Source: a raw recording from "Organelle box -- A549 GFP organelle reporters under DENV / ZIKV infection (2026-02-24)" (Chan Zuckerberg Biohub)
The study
Live A549 human lung adenocarcinoma cells, each well carrying one GFP-tagged organelle marker, are imaged in 3D every 6 h on a spinning-disk confocal, in two uninfected wells, a dengue well and a Zika well. For this marker there are 9 dengue fields (C3), 9 Zika fields (D3) and 17 uninfected fields (A3, B3).

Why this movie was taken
It is one field of dengue well C3, part of a systematic collection and not chosen for what it shows. Left: GFP-tagged VPS35, a retromer/endosome marker, as the archive's maximum projection, which may not span the full cell depth; gamma 0.7, fixed contrast, brightest parts can saturate. Right: label-free phase of the same field, one plane. Scale 0.352 µm per pixel. Four frames, at 0, 6, 12 and 18 h after the first; filming began a few hours after virus was added, exact delay and dose not given. No channel reports which cells are infected. Cells can move, divide or detach unseen between frames. No bleaching, drift or focus correction was added. Fields of one well may overlap and are not independent replicates.

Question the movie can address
Do the distribution and brightness of VPS35 signal, and the cells' shape and number, change over 18 h in a dengue-treated well, and how does this compare with Zika and uninfected wells?

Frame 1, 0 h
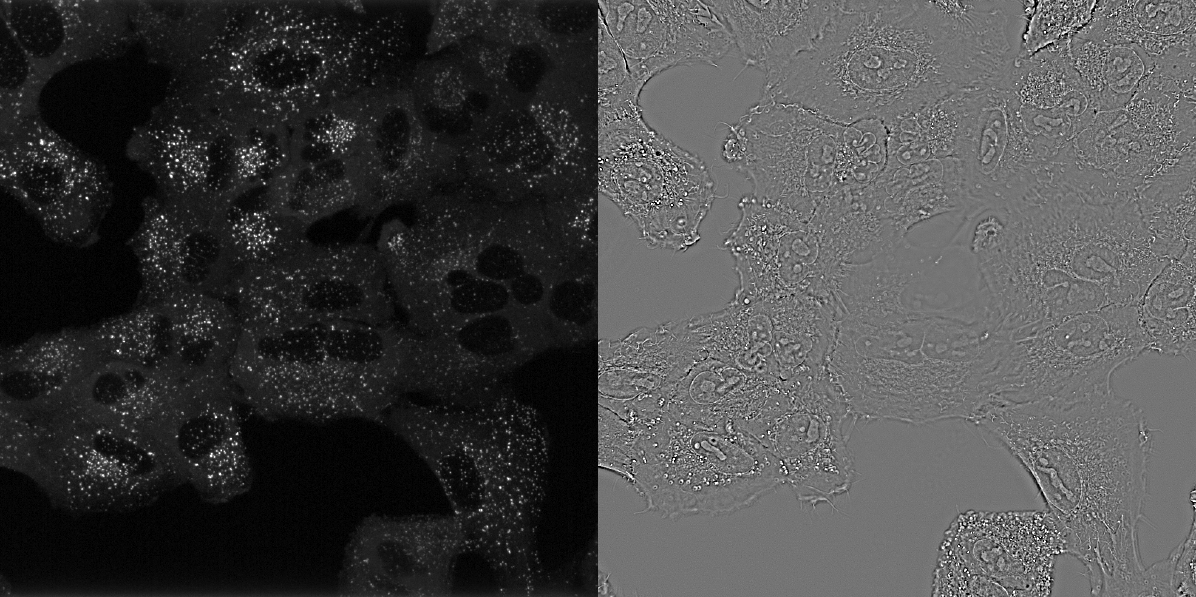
These A549 lung epithelial cells are sorting membrane cargo through endosomes, and VPS35 marks where. VPS35 is the core of retromer, which is known to cycle between cytosol and endosomal membrane, recruited there by Rab7 and sorting nexins such as SNX3 [PMC6031384]. It pulls receptors away from lysosomal breakdown and returns them to the Golgi or plasma membrane. The frame shows both pools: a faint cytosolic haze, excluded from the dark nuclei, and many bright puncta, probably retromer-coated endosomes.

Endosome placement varies between cells. Several hold a tight cluster beside the nucleus, as expected where dynein gathers endosomes near the microtubule-organizing centre, while broad, flat neighbours scatter smaller or dimmer puncta through the cytoplasm. Cell spreading, cell cycle or expression level could explain this. Most nuclei are smooth ovals, though a few are already notched or lobed.

Dengue is known to enter by endocytosis, fuse from acidified endosomes and replicate on ER membranes, so the experiment asks whether infection later disturbs retromer's abundance or location. At this point most cells are spread and attached in a patchy sheet, with over a quarter of the field bare and no widespread rounding. One compact, granular cell near the lower edge has brighter haze than its elongated neighbour but only small, weak puncta, so it is either thicker or holds less retromer on large endosomes. Virus was added hours ago, so this is not a pre-infection baseline, and no cell can be called infected.

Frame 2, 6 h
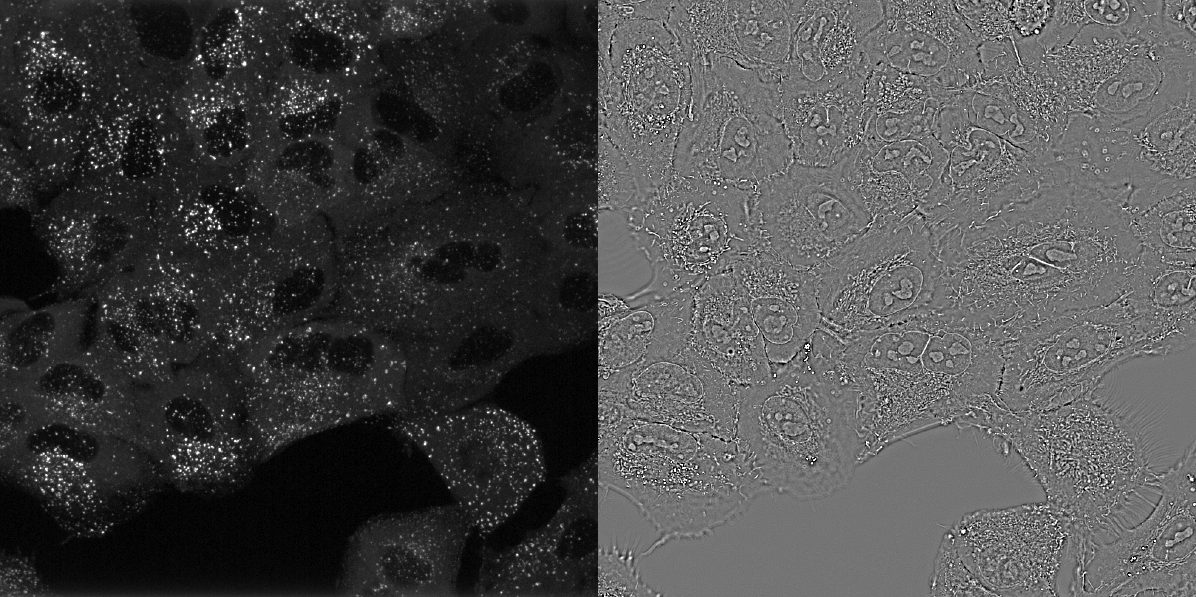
The A549 sheet is closing its gaps: cells have spread and moved into most of the open space at upper left, leaving only a small bare patch at the left edge, and bare area falls from about 28% to 17% of the field. Lamellipodial migration into free space, perhaps with some division, would explain this. It shows that the population is still motile and adherent, with no widespread loss of cells.

Retromer organization is broadly maintained through this rearrangement. VPS35 remains in discrete puncta over a cytosolic haze, with tight juxtanuclear clusters in some cells and scattered puncta in others. Mean signal over the cells is about a quarter higher than at 0 h, but haze and puncta rise together and puncta still hold just over a fifth of it. Crowding into thicker cells, different cells in view or a change in sampled depth could do that without extra endosomal recruitment.

Near the lower gap, one cell, probably the elongated one seen there before, appears to be in mitosis. It has drawn in to a compact shape anchored by fine radial retraction fibers, its nuclear outline and nucleoli are gone in phase, and VPS35 haze fills almost the whole former nuclear area while puncta stay dispersed. Nuclear envelope breakdown would produce all of this; stress or a shift in focal plane is less likely. The granular neighbour below remains attached, with bright haze and weak puncta.

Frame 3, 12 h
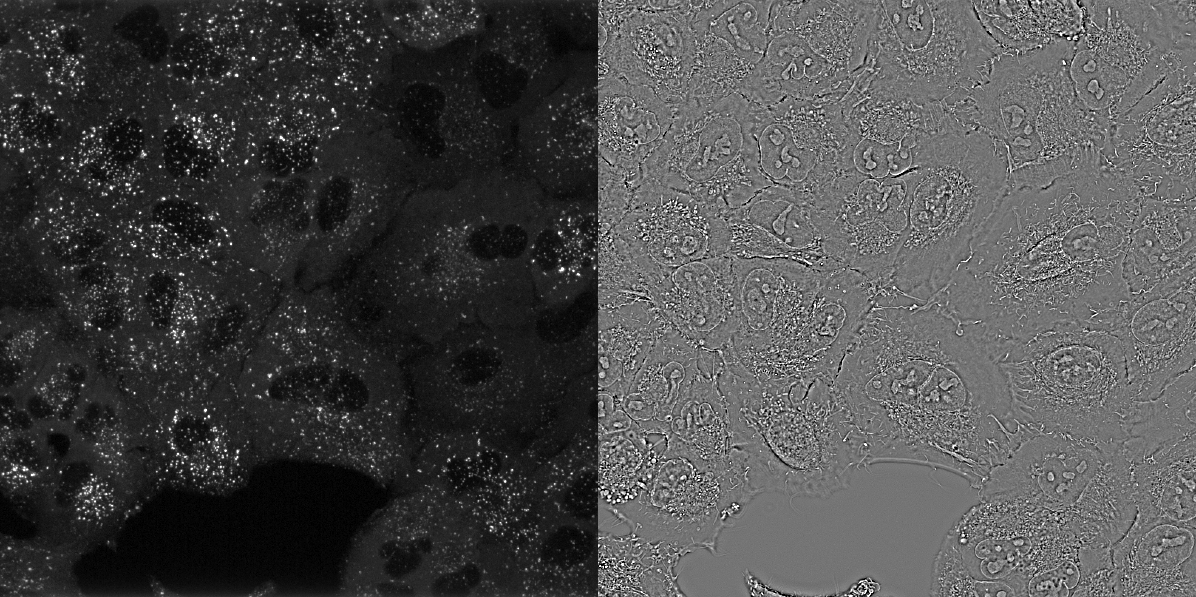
The A549 sheet keeps closing its open space, with bare area halving to about 9% of the field: the left-edge patch is gone, the binucleate cell bordering the lower gap has advanced, and neighbouring cells have filled the channel to its right. Spreading, migration and perhaps division could all contribute, and adhesion remains largely intact. The probable mitotic cell by that channel is no longer recognizable. Flatter cells with clear nuclei occupy its position, and one gathers VPS35 puncta beside its nucleus, as a daughter might after division, but lineage cannot be traced across the unseen six hours.

More nuclei are now notched or lobed, in a sample about half of those that could be judged against a fifth at 0 h. In several upper cells the nucleus bends around a finely granular juxtanuclear mass where VPS35 puncta collect. The centrosomal Golgi and endosome region could press on the nucleus like this, as could crowding. Flaviviruses, including dengue, are also known to concentrate ER into perinuclear replication compartments [PMC10754076], but no signal here reports ER or virus. At lower left, rounded dark areas in the haze are mostly lobes of such nuclei, with envelopes and nucleoli in phase; one is a bare pocket between cells.

Elsewhere retromer remains punctate, without general loss to the cytosol. Broad right-hand cells stay dim, while a cell at the right edge has large, bright puncta, through arrival or local endosome change. None of this identifies dengue infection.

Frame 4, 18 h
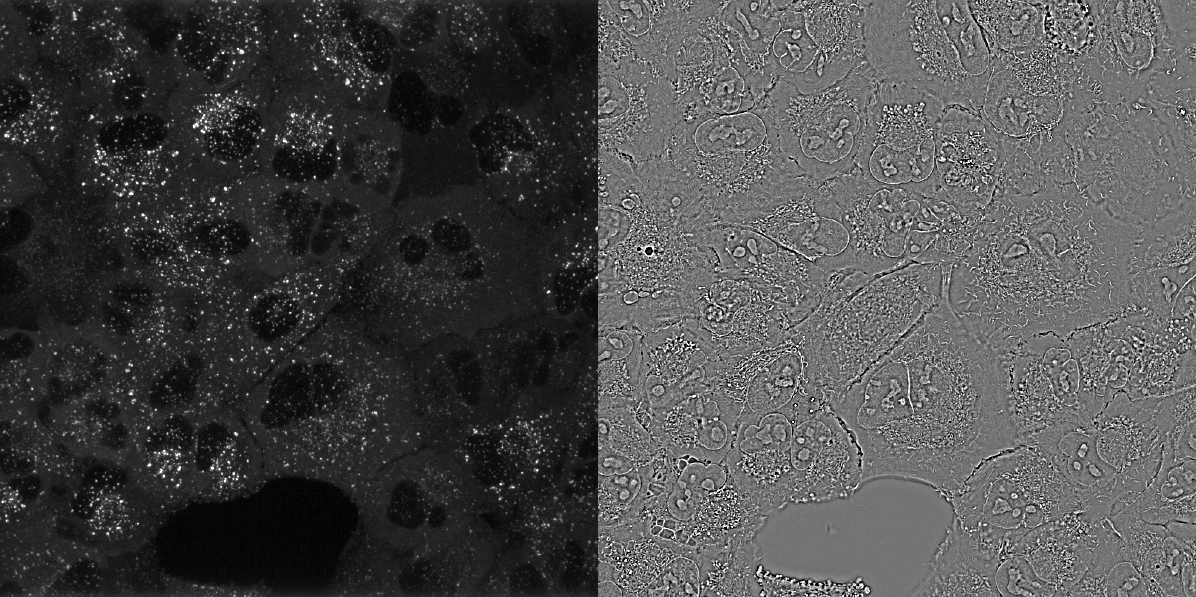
The A549 sheet continues to close, with bare area near 5% of the field: cells on both flanks have narrowed the lower gap and a granular cell now closes it from below, while its upper border has moved little. The large binucleate cell still borders the gap, so the population remains adherent, with no widespread rounding; one small, coarsely granular round cell at the upper edge may be dying or detaching.

At the gap's upper left, one nucleus ringed by bright VPS35 puncta at 12 h has given way to two neighbouring nuclei, each with a juxtanuclear cluster on the gap-facing side. Division followed by endosome regrouping would fit, but an arriving neighbour is equally possible.

Nuclear lobing has become common, in about three quarters of sampled nuclei. Two adjacent upper cells, probably a pair present at 12 h, now hold VPS35 in tighter caps on the indented side of the nucleus. Dynein-driven gathering, or displacement by a growing juxtanuclear compartment, could do this. The change is local: puncta are no more clustered across the whole field than at 0 h, when similar caps existed. Haze does not rise, so endosomal recruitment persists.

At the borders of a lower-left cell, phase shows honeycomb groups of clear compartments a few micrometres wide, one matching a dip in the haze that is dimmer than cytosol but brighter than bare substrate. They may be vacuoles, or leftover pockets between cells spanned by membrane strands. Stress or infection could produce the former.

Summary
A549 cells use retromer, built around VPS35, to retrieve cargo from endosomes before lysosomal breakdown. VPS35 is known to exchange between cytosol and endosomal membrane, and both pools are visible throughout as haze and puncta. At 0 h the cells formed a patchy sheet, some with endosomes clustered beside the nucleus and others with them scattered. Bare area then fell from about 28% of the field to 17, 9 and 5% at 6, 12 and 18 h. Migration and spreading, probably with division, would explain this. One compact cell at 6 h had retraction fibers, no visible nuclear outline and haze across its nuclear area, which makes mitosis likely; it was unrecognizable by 12 h. By 12 and 18 h many nuclei had become notched or lobed around a granular juxtanuclear mass that collects VPS35 puncta, and two upper cells held tighter caps at 18 h. Retromer stayed punctate without a general shift to cytosol, and most cells remained attached and flat.

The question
The movie answers this partly. The sheet becomes more continuous and nuclei more crowded, without widespread rounding or visible mass loss. VPS35 brightens by about a quarter between 0 and 6 h and then stays nearly level, while puncta hold 20 to 23% of the signal throughout. Caps tighten locally, but overall clustering of puncta does not rise. Five other fields were compared. A second dengue field and two uninfected fields also closed most of their gaps, ending at 6 to 10% bare, while two Zika fields kept 17 and 23%, having started no emptier than the uninfected ones. The share of VPS35 in puncta changed by only a few percent in every well, so no retromer change is specific to dengue here. Nuclear shape may differ: at 18 h, 22 of 28 sampled nuclei were lobed in the two dengue fields, against 8 of 25 in two uninfected fields and 4 of 12 in one Zika field. This was one observer's by-eye score on few fields, an automatic outline measure did not show it consistently, and fields of one well are not independent. No channel identifies infected cells, so no change can be assigned to dengue; saturation and uncertain depth coverage further limit brightness comparisons.

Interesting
First, several gap-border cells place VPS35 endosomes between nucleus and free edge, as at 0 and 6 h and in the neighbouring pair at 18 h. This could reflect migration polarity, with the microtubule-organizing centre facing forward. Confidence is moderate; frequent imaging with centrosome and microtubule markers, then dynein inhibition, would test it.

Second, nuclei increasingly bend around a juxtanuclear mass. In other work, Zika and dengue gather ER into perinuclear replication compartments, rising from about 16 h after Zika infection [PMC10754076], which would suit this place and roughly this time. Crowding, Golgi and endosome packing, or the abnormal nuclei common in this line could also do it, as uninfected cells and the 0 h frame show some lobing. Confidence that lobing increases in this field is moderate, in a viral cause low; nuclear and ER labels with NS3 or dsRNA staining, scored blind in all wells, would decide.

Third, clear honeycomb compartments at the borders of a lower-left cell at 18 h may be vacuoles, perhaps swollen endolysosomes or macropinosomes, or remnants of gaps between cells. Confidence in their identity is low. Membrane, Rab7 and LAMP1 labels plus dextran, with full-depth stacks, would distinguish these.

